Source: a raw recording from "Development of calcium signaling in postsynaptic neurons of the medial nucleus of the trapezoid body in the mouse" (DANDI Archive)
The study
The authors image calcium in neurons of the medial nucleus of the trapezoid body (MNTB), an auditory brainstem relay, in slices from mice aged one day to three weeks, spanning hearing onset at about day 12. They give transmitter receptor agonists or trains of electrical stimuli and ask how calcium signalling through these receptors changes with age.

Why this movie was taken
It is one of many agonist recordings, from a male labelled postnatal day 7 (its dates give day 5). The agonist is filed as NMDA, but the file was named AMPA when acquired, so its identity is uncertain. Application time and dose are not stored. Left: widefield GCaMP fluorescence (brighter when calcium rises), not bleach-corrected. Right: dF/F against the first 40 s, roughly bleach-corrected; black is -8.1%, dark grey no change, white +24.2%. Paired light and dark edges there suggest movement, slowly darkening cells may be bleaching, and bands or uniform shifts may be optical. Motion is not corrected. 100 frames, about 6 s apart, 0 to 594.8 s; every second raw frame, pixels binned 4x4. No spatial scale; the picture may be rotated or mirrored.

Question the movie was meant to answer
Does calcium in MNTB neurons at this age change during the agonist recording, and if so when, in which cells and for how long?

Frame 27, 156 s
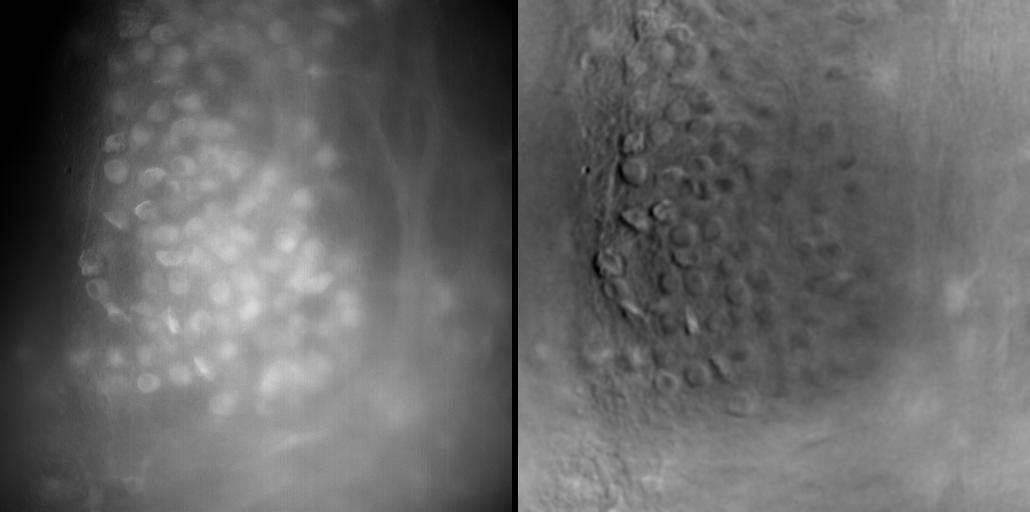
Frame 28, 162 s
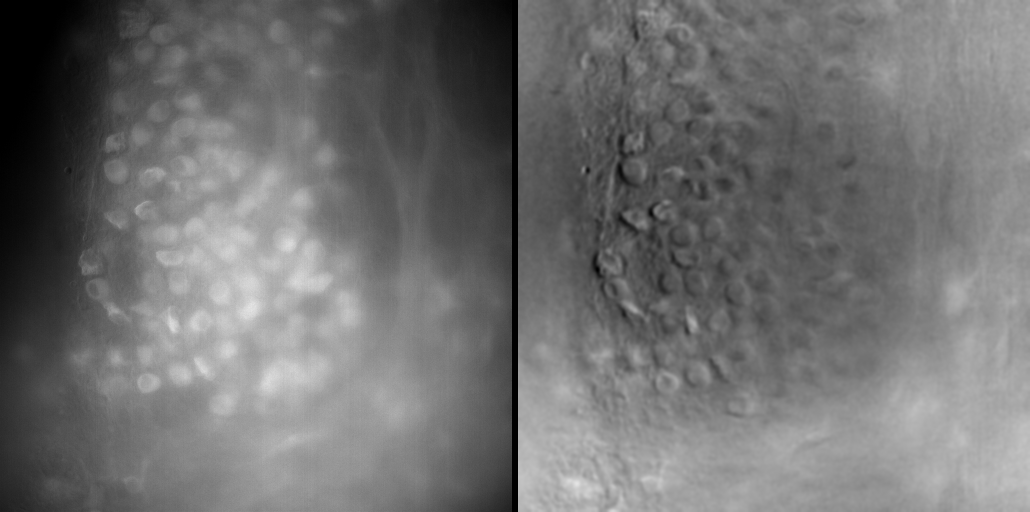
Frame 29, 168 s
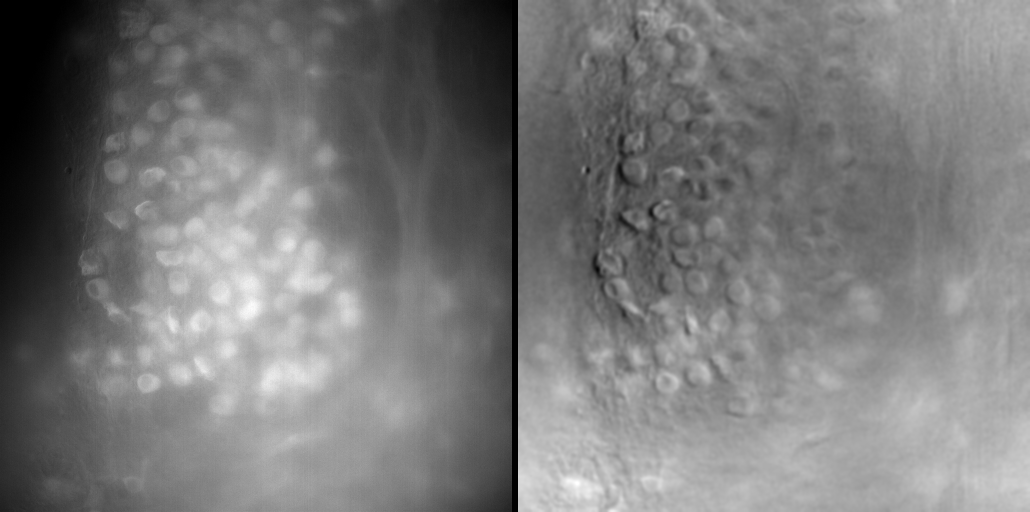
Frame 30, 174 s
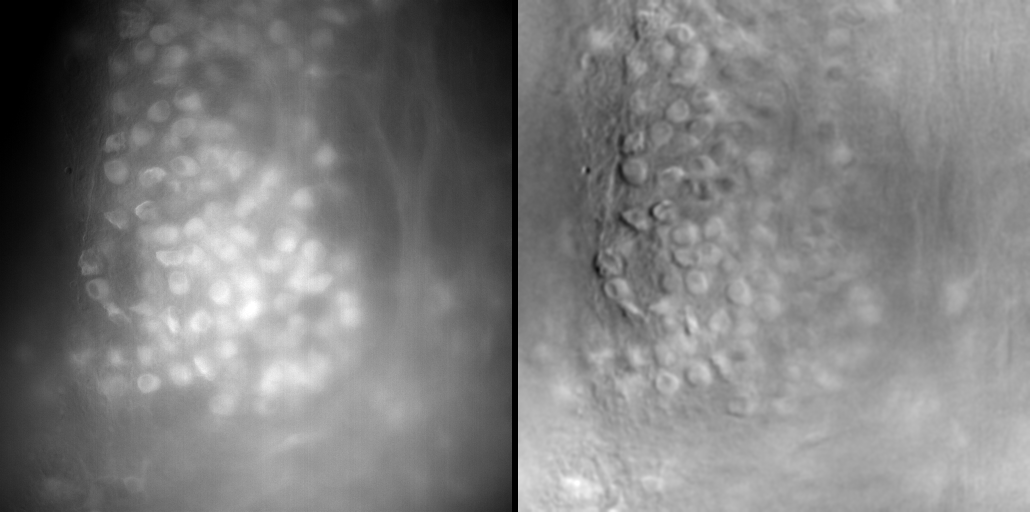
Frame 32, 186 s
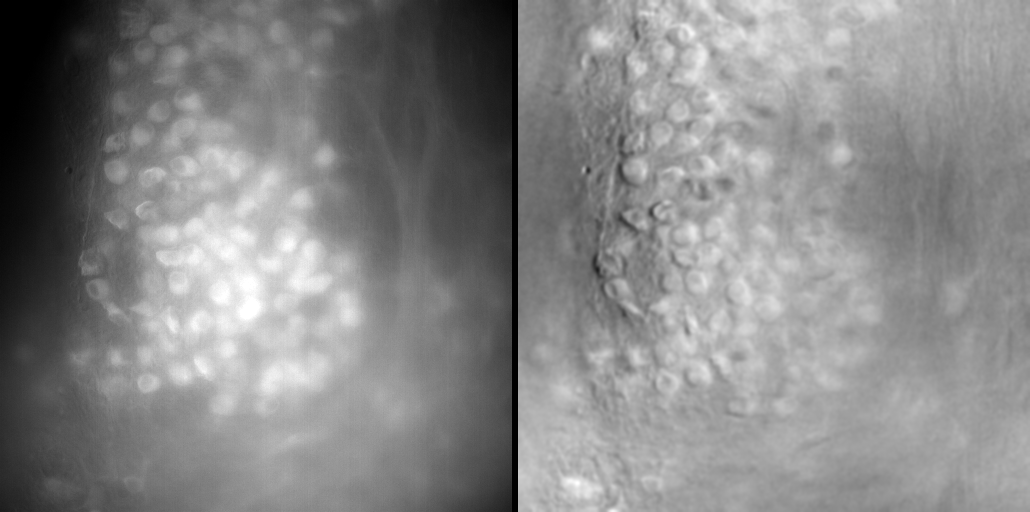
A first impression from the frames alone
Tissue around the MNTB responds before its principal neurons. Seen: from about 150 s the surround brightens in a border that curves around the nucleus, with soft soma-sized patches beside the strands and a star-like patch toward the upper strand side. The principal neurons stay near baseline until about 162 to 168 s, and the surround is already dimming by 180 to 186 s while the nucleus still rises. Inference: non-MNTB neurons, glia or neuropil may be more sensitive, less magnesium-blocked, or reached first by drug. Dim baseline tissue also gives a larger dF/F, so the lead could partly reflect detection threshold.

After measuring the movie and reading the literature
Tissue around a relay nucleus answers first
In one young mouse brainstem slice washed with a glutamate-like drug, labelled tissue and a few cells around an auditory relay nucleus brightened 12 to 24 seconds before most of the relay's own neurons; other slices show the same order less clearly, and the cause is untested.

What is missing comes first: nothing here measures drug concentration around each cell, so a difference in sensitivity cannot be separated from a difference in drug access. The strict onset test also gave leads of only 0-1 frame in the four other movies where it worked.

The MNTB is a compact cluster of glycinergic relay neurons. The sensor is driven by GlyT2-Cre, so other glycinergic cells and fibres should carry it too. In the main movie the tissue around the cluster does brighten first. The right flank starts at frame 25 and is half-risen at 26.1. Of 52 MNTB somata measured against their local rings, 50 reach half-rise after frame 27.0, while 90% of 136 unselected surround tiles do so by 27.1. The mean of 62 responding somata (of 79) is flat through frame 27. The lead is 12-24 s. Absolute brightness gives the same order. Against this, the flickering bottom strip passes its onset threshold only at frame 28, two hand-picked surround spots were late, and one strong early patch lay inside the nucleus. Surround dimming is mild and seen at 2 of 3 sites.

Elsewhere, the surround leads at half-rise or fraction of peak in 4 of 5 movies. That measure also favours any tissue that simply rises faster. The sister slice (256) shows discrete cells outside the nucleus, some multipolar, jumping within one frame; the MNTB response is small but starts in the same frame.

Could the processing make this? Binning and keeping every second raw frame limit timing to 6 s, against a lead of 3-4 frames. Registration and raw units remove the dF/F and bleaching steps. Blur can carry early surround light into the nucleus, but not create an earlier surround. Widefield does sum depths, so surround light may come from another depth, where drug arrives at another time.

My preferred reading is that labelled neighbours respond to a lower agonist level during wash-in, since early tissue flanks a later nucleus on three visible sides and the border is a step. I put it at 45%, with unequal access at 30%: the nucleus has its own 3-frame gradient, and sharper cells tend to be earlier. Glia, Mg block and receptor type are untested, and the agonist is uncertain.

The source paper, in the passages read, averages 8-12 MNTB cells and reports peak and area. What remains new is the timing of the tissue outside. Cell-type differences in NMDA receptors are known elsewhere. Graded doses with a tracer and depth-resolved imaging would decide.

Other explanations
1. Unequal drug access by depth or tissue (about 30%). For: no tracer; widefield mixes depths; main-movie surround patches are blurred; the nucleus has its own 3-frame gradient (rho with y -0.74, n=52); sharper somata tend to be earlier (rho -0.27, p=0.056), the direction this rival predicts. Against: step at the border; in-focus early cells beside in-focus MNTB cells in 256. Not excluded.
2. Slower MNTB rise, or more GCaMP or buffering, rather than later start (about 12%). For: half-rise leads exceed onset leads in the other movies, and MNTB is brighter. Against: main-movie local mean is flat through frame 27; brighter somata rise earlier (rho -0.48), though confounded with position.
3. Simple lateral flow front (about 5%). For: right precedes bottom and lower left by about 1 frame. Against: the nucleus between them is later than all three.
4. dF/F or detection threshold in the main movie (about 3%). Against: larger absolute change first; MNTB top (F0 2583) late, surround bottom (F0 3095) early; 18 dim somata have median 30.2.
5. Flicker, motion or optical swelling (about 5%). The diffuse part could include swelling. Against: quiet right strip (SD 4-7) and discrete ring-subtracted cells.
6. Early diffuse light is MNTB axons, or surround inhibition delays MNTB: untested.

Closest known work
Nearest opened paper: PMC13679670 (opened in part), same data and mice; it reports MNTB peak and area for NMDA and AMPA. Left as new: the timing of tissue outside the MNTB relative to it. PMC4114201 (opened, passages): glycinergic VNTB neurons near the MNTB project to it, so labelled neighbours are expected; no agonist timing in passages read. PMC10168349 (opened, passages): inferior colliculus VIP neurons have GluN2C/D receptors conducting at rest, an example of cell-type difference in NMDA receptors; other region and method. PMC4973988 (not opened; abstract): non-MNTB inhibition of gerbil MNTB. Ten title/abstract searches found no report of surround-before-MNTB onset.

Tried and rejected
4-SD onset failed or was unreliable on the bottom strip (main), bottom of 149 and both surround strips of 293, owing to flicker. Switching to half-rise and fraction of peak favours the surround-first reading, because it mixes slow rise with late start. Steepest-rise frames, MNTB v surround: main 29 v 26/28/28; 256 25 v 25/26; 295 30 v 29; 149 33 v 36/28; 131 31 v 28; 293 36 v 27/27; the 149 bottom and 256 bottom values do not support a lead. First coordinates for 256 cells were wrong, corrected by peak finding; 7 of those 12 peaks were not in the upper-right surround, and one nucleus-side spot (137,115) rose at frame 26, one frame after the surround. Half-rise maps were invalid in the top band of 149 and dim areas of 293. Rejected for the main movie: pure dF/F effect, simple left-right flow front.

